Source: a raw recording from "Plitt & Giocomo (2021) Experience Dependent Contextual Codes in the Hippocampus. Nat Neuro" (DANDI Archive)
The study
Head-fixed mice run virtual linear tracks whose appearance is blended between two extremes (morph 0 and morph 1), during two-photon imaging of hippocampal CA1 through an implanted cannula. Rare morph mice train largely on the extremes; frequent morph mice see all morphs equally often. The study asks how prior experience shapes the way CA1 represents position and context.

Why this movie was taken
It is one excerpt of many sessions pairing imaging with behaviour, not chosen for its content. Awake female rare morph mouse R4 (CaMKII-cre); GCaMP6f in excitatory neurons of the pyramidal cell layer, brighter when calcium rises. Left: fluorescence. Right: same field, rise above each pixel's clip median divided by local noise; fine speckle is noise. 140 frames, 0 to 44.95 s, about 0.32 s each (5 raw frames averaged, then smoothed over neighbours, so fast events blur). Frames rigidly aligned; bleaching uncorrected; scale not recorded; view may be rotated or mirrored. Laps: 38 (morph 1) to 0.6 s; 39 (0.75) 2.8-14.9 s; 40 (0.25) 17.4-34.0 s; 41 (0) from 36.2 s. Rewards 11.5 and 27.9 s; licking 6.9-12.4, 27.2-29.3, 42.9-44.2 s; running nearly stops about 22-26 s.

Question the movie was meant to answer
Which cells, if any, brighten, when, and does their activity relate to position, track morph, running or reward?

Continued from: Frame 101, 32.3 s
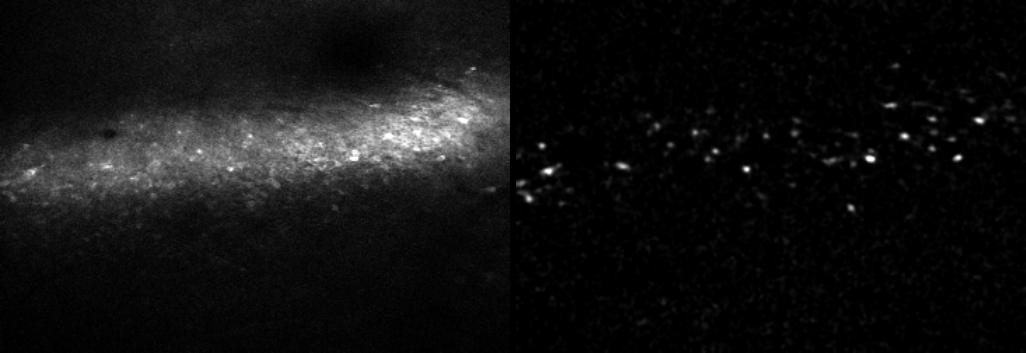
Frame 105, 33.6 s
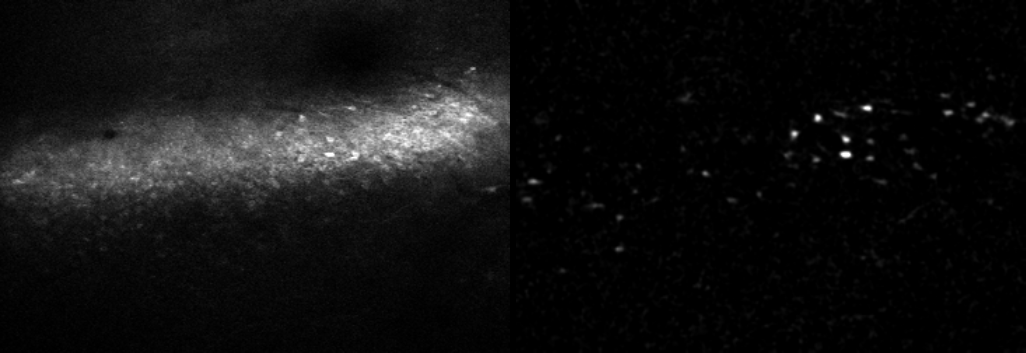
CA1 makes one more handover just before lap 40 (morph 0.25) ends, and does so with cells that did not mark the ends of laps 38 and 39. The mid-band soma that was strong at 32.3 s is lost almost at once, the cells at the opposite end are mostly gone by 33.6 s, and the strongest soma near the cluster holds to 33.0 s before fading. All fade before the lap ends at 34.0 s, so leaving the track cannot have switched them off; leaving their place fields is likelier.

Replacements gather between mid-band and the former cluster. One soma climbs from 32.7 s, peaks at 33.0–33.3 s and weakens as another above it builds. A second, beside the fading strong soma, rises abruptly at 33.3 s and dominates by 33.6 s. Both are visible together, so this is a second cell firing, not a shifted one. An edge cell also strengthens.

With licking and reward over 4 s past, end-of-track tuning is likely. Yet the ensemble that recurred at the ends of laps 38 (morph 1) and 39 (morph 0.75) is silent here: no active sites are shared, and the patterns are uncorrelated. This fits CA1 remapping, meaning that a different context recruits different place cells, though a single morph 0.25 lap cannot exclude drift or the effect of the earlier pause.

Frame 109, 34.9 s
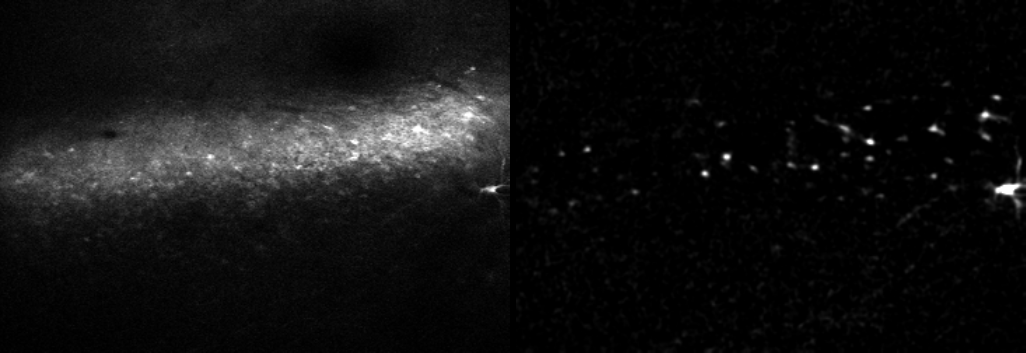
CA1 passes activity into the lap gap as one neuron outside the main band has an unusually large calcium event. Its soma, faint at 34.0 s, climbs steeply by 34.3 s and stays intense to 34.9 s, while branches radiating from it brighten too. Intense firing probably carries calcium into its dendrites, though a plateau remains unproven. It is probably a displaced pyramidal cell, given the CaMKII-cre targeting; an interneuron with off-target expression is possible. A thin process nearby is active before this rise, so it may belong to another cell.

The dominant end-of-lap soma holds past lap end, then drops by 34.6 s; the edge cell weakens only by 34.9 s. A neighbouring soma and several tailed cells strengthen instead. A sharper vessel-like line suggests a focus shift may help reveal processes, but not explain these opposing changes.

A mid-band pair also emerges, but it lies well away from the pairs seen in the two earlier gaps, and the population as a whole shares no more cells with those gaps than chance predicts. The gap itself therefore does not switch on a fixed set of cells; what fires here seems to depend on the lap just run. Lap 41 has not begun, so running through morph 0 cannot be the trigger.

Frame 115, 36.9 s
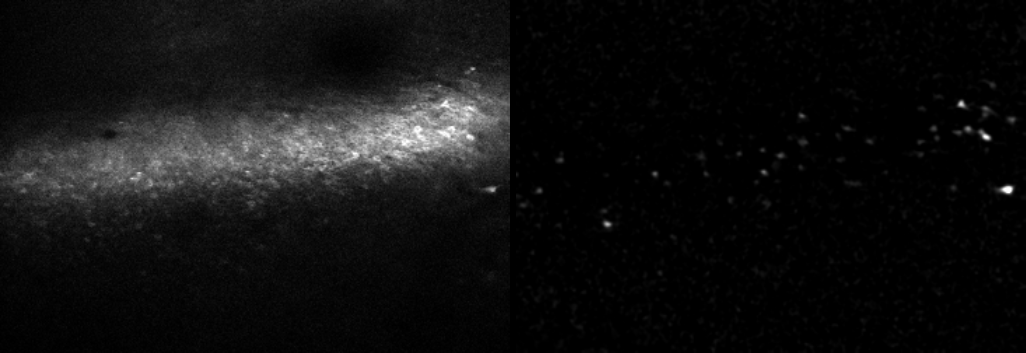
CA1 retires most of its gap-active cells as lap 41 (morph 0) begins, while the outlying neuron recovers slowly from its large event. Its branches dim from 35.2 s and are nearly gone by 35.9 s, but its soma remains intense to 36.9 s. As with the earlier arbor-lighting cell, this fits faster clearance from thin dendrites, with a large somatic load or continued firing. The nearby thin process fades alongside the branches, so its ownership remains unclear.

The mid-band pair decays unequally and is mostly lost by 36.2 s, before or at lap onset. Near the band's end, an elongated soma strengthens to 35.9–36.2 s and persists as its neighbours fade.

After onset at 36.2 s, one soma there builds by 36.9 s, and an off-edge cell toward the opposite end brightens by 36.5 s. The first soma is the very cell that was strongest as lap 38 ended and fired again as lap 39 ended, but its former companions stay quiet. It was silent at the end of lap 40. A cell that moves from the end of the track to its start, without its ensemble, is what remapping would look like, though one lap of morph 0 cannot establish a new field.

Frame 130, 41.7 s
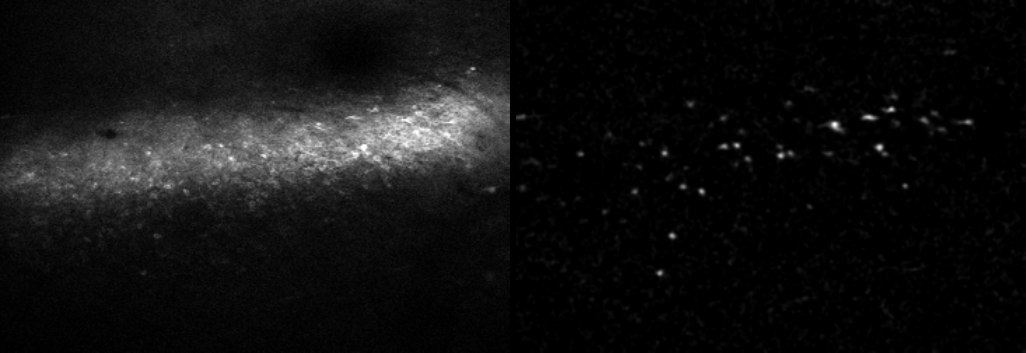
CA1 relays activity through several scattered groups of pyramidal cells as the mouse advances through lap 41 (morph 0). The outlying neuron finally recovers, dimming sharply by 38.5 s and nearly vanishing by 40.7 s, so firing probably stopped. The onset soma at the band's end peaks at 37.2–37.5 s and is faint by 38.5 s.

At the opposite end, three neighbours peak in turn at 36.9, 37.5 and 38.5 s; a fourth dominates at 39.5–40.1 s. Two cells beyond the band's edge remain visible from 37.5 to 41.7 s, one strongest at 40.7 s, implying continued or repeated firing.

Tailed cells peak about 3 s after onset, then yield to a compact soma that persists. Focus shifts could favour the tails, but not a nearby pair whose members swap dominance at fixed sites.

More mid-band cells join by 41.7 s. With licking and reward absent, place firing is likely. The cells differ from those that fired over the same early stretch of lap 40 (morph 0.25), and from those at lap 39's onset. That fits context-dependent cell sets, but with one lap of each, lap-to-lap variability is also possible.

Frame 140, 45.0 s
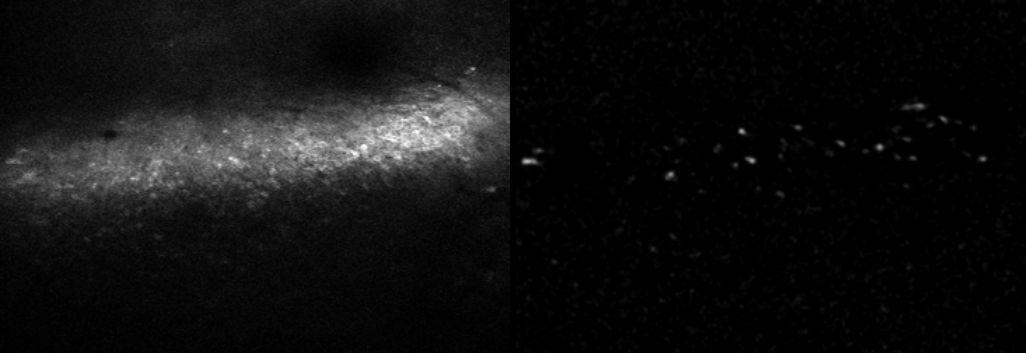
CA1 makes its last handover of the clip as the mouse slows, and starts and stops licking in lap 41 (morph 0), with no reward delivered. The strong soma from 41.7 s is lost by 43.3 s, as are the two cells beyond the band's edge. A mid-band soma climbs abruptly by 42.4 s and stays intense to 42.7 s, so it precedes licking at 42.9 s; a lower-edge cell follows a similar course. Both then weaken while licking continues, which argues against simple lick-driven firing.

A soma farther along the band appears at 43.3 s and wanes, while a cell at that end holds to 45.0 s. Elongated signals build at the opposite end by 44.0 s, where sharper vessel-like lines leave a focus shift possible. The cell that switched on near 235 cm and around lick onset in laps 39 and 40 stays silent here, although the mouse passes that place and licks. Neither position nor licking alone drives it; morph or reward expectation may matter.

Across laps, sparse, staggered groups accompany progress along the track, with no broad activation after reward. One ensemble marked the ends of laps 38 and 39 (morphs 1 and 0.75) but not of lap 40 (0.25). That supports place coding that changes with morph, but four morphs seen roughly once each cannot settle it.

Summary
CA1 pyramidal cells fire in small, scattered, overlapping groups as the mouse moves along the track. Firing admits calcium, which GCaMP6f reports; when firing stops, the signal fades, so the active set keeps changing while most of the layer stays near baseline. The group active as lap 38 (morph 1) ended (0–0.6 s) returned, largely cell for cell, as lap 39 (0.75) ended (14.2–14.9 s), and the first cells of the following gap returned in the same order. The end of lap 40 (0.25) used other cells (33.6 s). Within lap 39, a few cells stayed active while the mouse slowed, licked and was rewarded (7.8–12.9 s). In lap 40, activity fell to its lowest around the pause (25.5 s), and by 26.5–27.2 s about half of the cells active before it had returned. Two cells lit up branching processes, near 27.8 s and 34.3–34.9 s. In lap 41 (0), turnover continued through licking without reward. Staggered place fields probably explain most of this.

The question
Partly answered. About a dozen to two dozen sites are active at a time.

Position: the ends of laps 38 and 39 shared 10 of 13 active sites (0.8 expected by chance; pattern correlation 0.80). This is the strongest evidence here for position-linked firing.

Morph: none of those cells marked the end of lap 40, and the onsets of laps 39, 40 and 41 shared no more cells than chance. Another recording of this mouse agrees: end-of-lap cells partly returned between two morph 1 laps (0.42), but not in the morph 0 lap between them (0.04). A change of cells with morph is therefore likely but unproven, as each morph was seen about once here.

Running: activity collapsed in the pause and many of the same cells resumed with movement, about 20–30 cm farther on.

Reward caused no broad activation at 11.5 or 27.9 s; the overall signal peaked just before the second. The soma that grew from 28.1 s had fired before reward, so it is not a reward responder. Licking is no simple driver. One cell switched on near 235 cm and around lick onset in laps 39 and 40, but not in lap 41, so position, reward expectation and morph remain entangled for it.

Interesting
1. The end-of-lap sequence recurred in laps 38 and 39 and continued about 1 s into the gap (0–1.6 and 14.2–15.8 s), then diverged. CA1 may have reused one map for morphs 1 and 0.75 and another for 0.25. Recurrence is clear; morph as the cause is likely. Against a simple two-map picture, laps 40 and 41 (0.25 and 0) did not match either. Test: compare registered cells over many laps of every morph, controlling for speed and lap order.

2. Two neurons brightened along their branches as well as their somata (27.8 and 34.3–34.9 s), and the branches dimmed first. This could reflect bursts or dendritic plateaus that form place fields. Strong dendritic calcium is likely; plateaus are a guess. Test: follow these cells on later laps for a new field, and record voltage in soma and dendrite.

3. One mid-band soma climbed and held while the mouse barely moved (23.9–26.5 s). It could encode the occupied place, as some CA1 cells do during immobility (PMC13400744), or immobility itself. The persistence is clear, its meaning uncertain. Test: compare many pauses at different positions, with field recordings to check for sharp-wave ripples.

